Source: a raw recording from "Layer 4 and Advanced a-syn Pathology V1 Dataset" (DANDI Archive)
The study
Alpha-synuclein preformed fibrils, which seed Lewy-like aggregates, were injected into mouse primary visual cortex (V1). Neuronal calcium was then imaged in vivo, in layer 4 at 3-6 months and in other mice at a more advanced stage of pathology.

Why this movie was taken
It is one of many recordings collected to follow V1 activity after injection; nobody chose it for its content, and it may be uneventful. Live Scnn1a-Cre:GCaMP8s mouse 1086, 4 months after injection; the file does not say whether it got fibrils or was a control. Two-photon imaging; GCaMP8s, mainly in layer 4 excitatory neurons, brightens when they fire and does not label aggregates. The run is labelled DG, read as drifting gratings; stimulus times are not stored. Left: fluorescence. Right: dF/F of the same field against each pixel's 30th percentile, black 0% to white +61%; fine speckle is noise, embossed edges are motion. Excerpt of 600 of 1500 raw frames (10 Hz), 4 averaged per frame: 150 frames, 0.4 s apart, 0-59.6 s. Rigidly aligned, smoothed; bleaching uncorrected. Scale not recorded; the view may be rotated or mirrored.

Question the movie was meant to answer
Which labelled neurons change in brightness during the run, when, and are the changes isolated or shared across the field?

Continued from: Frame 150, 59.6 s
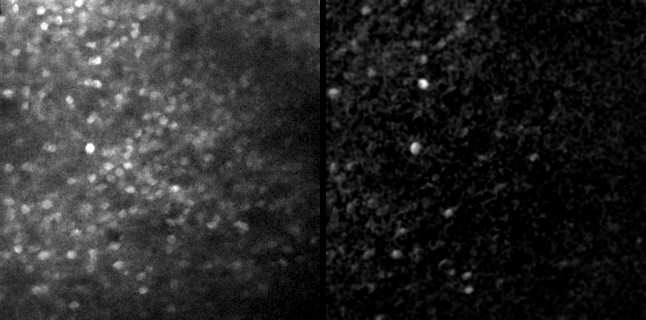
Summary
Layer 4 excitatory neurons of V1 normally relay thalamic and local input to layer 2/3. Each burst of firing admits calcium, which brightens GCaMP8s until it is cleared. Over this minute, two kinds of signal overlapped. Sparse somata rose and faded on their own schedules: two stood out at 0 s, one compact soma lasted from about 5.6 to 13.2 s, an upper neuron from 20.8 to 24 s, a mid-field neuron from about 36.4 to 40 s, and one in the weakly expressing area from 41.2 to 44 s, the largest single event.

Across them, a signal shared by somata and neuropil rose and fell about every 4.0 s. Its main troughs lie near 5.2, 9.2, 13.2, 16.8, 20.4, 24.8, 28.4, 32.8, 37.6, 40.8, 44.8, 48.8, 53.2 and 56.8 s, with smaller dips between some of them. This rhythm carries about 45% of the field's variation once slow drift is removed. Sideways motion does not follow it. It recurs in another grating run of this mouse and more weakly in a second mouse, but was not found in this mouse's spontaneous run, so it is probably the stimulus cycle. In other mice, V1 neuropil in layer 2/3 responds to moving gratings more reliably than somata do [PMC5519560]. The later troughs look deeper partly because fluorescence drifts down by about 13% over the minute. Trough frames keep the normal cell pattern, so they are not losses of focus, but they are not proof of silence either.

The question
The movie answers this in good part: changes are both isolated and shared. Isolated activity is best seen at 13.2 s and 52.4 s, when a few somata stand out from a near-empty field, and at 59.6 s. At 20.4 s many upper somata are raised together, and at 36.0 s two mid-field neighbours are active with different timing. The shared rhythm touches nearly every cell and scales with its brightness, which argues against stray light from a display. About one soma in ten keeps the beat even after its local neuropil signal is removed; none did in the spontaneous run. The clearest, a lower neuron, brightens near 3.6, 8, 12, 16, 20, 24, 32, 36, 40, 44, 48, 52 and 56 s, and only weakly near 28 s, as the shared signal falls. Without stimulus times, orientation tuning cannot be judged, and with treatment unknown, nothing here can be attributed to alpha-synuclein.

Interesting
First, that lower neuron peaks most of a second after the shared signal, in nearly every cycle and with very different strength: weak at 28 and 40 s, strongest at 52 s. It may respond to a grating's end or onset, with its size set by orientation. I am confident of the locking, not of the cause. Gratings with logged times and directions would test it.

Second, some somata stay raised for seconds while others fade within about one, and close neighbours peak separately, as at 34.0-40.0 s and in the trio at 49.2-55.2 s. This could reflect sustained firing, differing gain or tuning, or slow calcium clearance, perhaps relevant to cell health. My confidence is moderate. Spike inference from neuropil-corrected raw-rate traces, plus cell-attached recording, would test it.

Third, the shared rise is sometimes uneven: at 38.8 s it is about twice as large in the upper and middle field as in the lowest part. Upper and lower field nevertheless rise and fall together with no measurable delay. This could mean locally stronger neuropil drive or a tilt in focus. My confidence is low. Pupil and running records, a calcium-independent fluorophore and multi-plane imaging would separate these.

